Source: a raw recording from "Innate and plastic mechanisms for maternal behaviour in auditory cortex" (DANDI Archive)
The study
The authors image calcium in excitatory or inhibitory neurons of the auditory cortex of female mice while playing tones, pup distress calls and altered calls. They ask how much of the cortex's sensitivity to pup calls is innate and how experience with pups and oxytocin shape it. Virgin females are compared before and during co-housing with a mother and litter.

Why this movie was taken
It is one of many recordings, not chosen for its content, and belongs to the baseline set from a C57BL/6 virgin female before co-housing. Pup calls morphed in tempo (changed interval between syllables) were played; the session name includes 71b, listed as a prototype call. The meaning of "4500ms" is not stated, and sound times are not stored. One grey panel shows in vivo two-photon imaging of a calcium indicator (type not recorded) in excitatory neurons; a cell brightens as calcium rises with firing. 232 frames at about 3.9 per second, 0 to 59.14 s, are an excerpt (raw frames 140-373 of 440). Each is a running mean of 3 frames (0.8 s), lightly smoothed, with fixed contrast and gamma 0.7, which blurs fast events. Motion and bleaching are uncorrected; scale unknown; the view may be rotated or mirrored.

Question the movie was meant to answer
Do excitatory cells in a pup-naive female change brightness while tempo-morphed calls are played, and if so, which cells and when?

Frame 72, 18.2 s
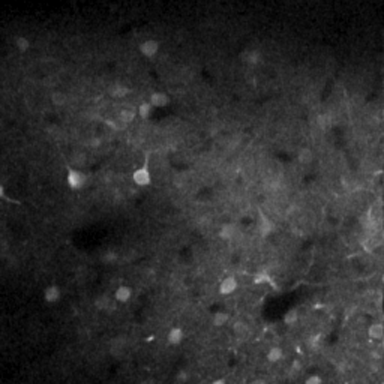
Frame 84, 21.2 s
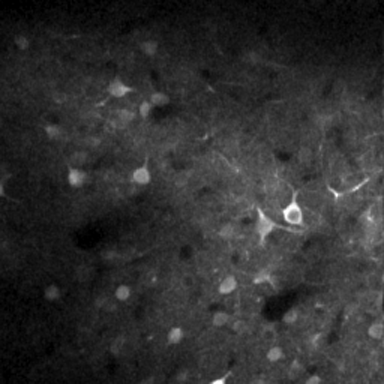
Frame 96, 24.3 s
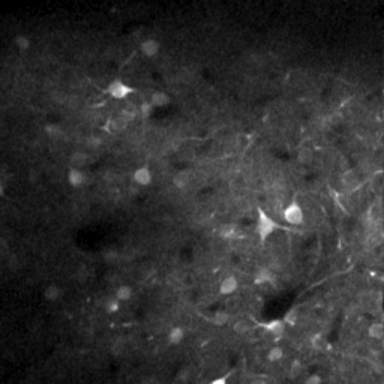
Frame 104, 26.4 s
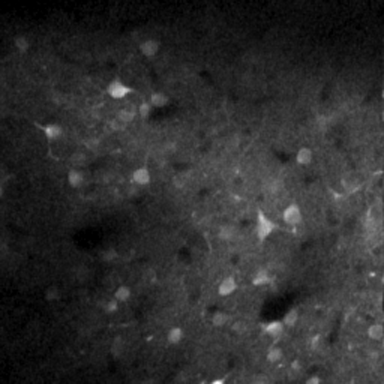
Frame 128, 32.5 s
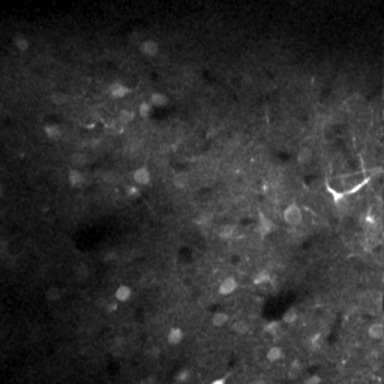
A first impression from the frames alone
A curved edge process and a distant beaded dendrite light together at least three times, mostly without the nearby swelling. Seen: both are bright at 11.8 s, at 43.8-44.0 s and at 50.7-51.7 s. Both may also be faintly present at 0.0 s. The swelling is only a weak glow at 11.8 s and hardly brightens at 50-51 s. The notes treated the 50 s event as new and did not link it to 11.8 s. Inference: the two are probably dendrites of one unseen neuron, or of two neurons with common input, which makes the curved process less likely to belong to the edge neuron. Branch-restricted calcium entry in the edge neuron remains possible.

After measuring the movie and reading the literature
Two separated dendrites repeatedly light up together
Two nerve-cell branches that look separate brightened together in all seven complete large events over two recordings, usually without their bright neighbour, so they are probably parts of one neuron lying mostly outside the image, although no join between them could be shown.

Whether the two branches belong to one neuron needs a volume stack, which does not exist here, and a join that I first took as proof failed when tested.

In this pup-naive female's auditory cortex, a curved process lies below a bright swelling at the right edge, and a beaded dendrite about 50 pixels further down. The first reader saw them light together, mostly without the swelling. That is confirmed: they share 4 of 4 complete large events in this movie and 3 of 3 in a second recording of the same field. The local-background-subtracted traces correlate at 0.95 with no lag, at 0.94 when the events used to draw the regions are left out, and at 0.93 in the second recording. Such pairs are rare: 0.4% of similarly spaced pairs in each movie exceed 0.9.

The swelling is probably another cell. It rises by 10,020 units in its own event while the beaded dendrite gains 824, and it hardly changes in the events at 11.8 and 51 s. Separation is less clean for the curved process, which touches the swelling and rises by 3,422 with it. The correlations with the swelling are not zero, but in the second recording they fall from 0.62-0.67 to about 0.1 once the process's own fork is masked out.

In that recording a lit path appeared to join the two at 44 s. Its lower arm lights again at 53 s with both branches silent, so at least that part is another neurite. What remains for one neuron is the timing, two further fragments and a diffuse glow that follow the pair. Against it, other neurites fire with the pair in some events, but they part from it in others. I put one neuron at 0.82 and two neurons with common input at 0.12.

The three-frame running mean could hide lags below about 0.8 s and raise correlations slightly, but it cannot create seven separate shared events; using every third frame gives the same result. A single plane could hide a join or make crossing fibres look joined. The excerpts cut off two events and cover only part of each recording. Cause, cell body and any relation to sound are untested.

The biology is ordinary: sibling branches of one cortical neuron are known to correlate at 0.92 (PMC6974354), and most dendritic transients are global (PMC6821494). Only this example is new. The source paper could not be opened.

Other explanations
1) Two neurons with common input, about 0.12. For: no join; separate bright spots fire with the pair at two of three 701 events (2,917 and 2,758 units, then -393) and at the main clip's start and end (3,018 and 2,541), though not in its four complete events (384/-640/-2,122/-109). Another branch joins at the third 701 event (2,939). Against: those other structures part company with the pair, whereas A and B did not in 7 of 7 events.
2) Branch-restricted calcium in the edge neuron, about 0.05. For: A abuts S, rises partly with it, and A-S correlation is not zero. Against: B gains 824 when S gains 10,020, and S barely changes at 11.8 and 51 s. A cannot be cleanly separated from S at 36 s.
3) Motion, display or averaging artefact, below 0.01: drift is small, and held-out and every-third-frame tests hold.
4) Axon rather than dendrite for beaded B: not excluded; compatible with one neuron.

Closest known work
PMC6974354 (opened by passages), nearest: tuft branches of one layer 5 neuron in mouse V1 correlate at mean r=0.92, with branch-specific transients below 3%. Same: separate-looking branches co-activate at r=0.92-0.95. Differs: identity proved there by sparse labelling and z-stacks, not here; auditory cortex here.
PMC6821494 (opened by passages): most dendritic transients in motor cortex coincide with global events; soma imaged together with dendrite.
PMC12121936 (opened by passages): pieces of one neurite can appear as distant regions and are grouped by correlated activity; tested on hippocampal axons.
Left as new: only the particular example.

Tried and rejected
My earlier claim that 701 shows the branches joining is withdrawn. Its path test used a weak null (random places without bright endpoints). With bright endpoints in the same image the A-B path beats all null paths in events 1 and 3 but not event 2, where 14% of null paths equal or beat it, and the path's lower arm lights alone at 53 s. In the main movie the path minimum (116) is no larger than the noise SD (117), and across single events it falls to -345. Flank-subtracted values along the path are distorted by bright neighbours, so a check used unsubtracted differences.
Unsubtracted A trace rejected: it picks up S at 36-38 s. Regression map failed on a syntax error. Faint lower dendrites (r 0.33 and 0.48) not assigned to the pair. Later session 15980712 not registrable.

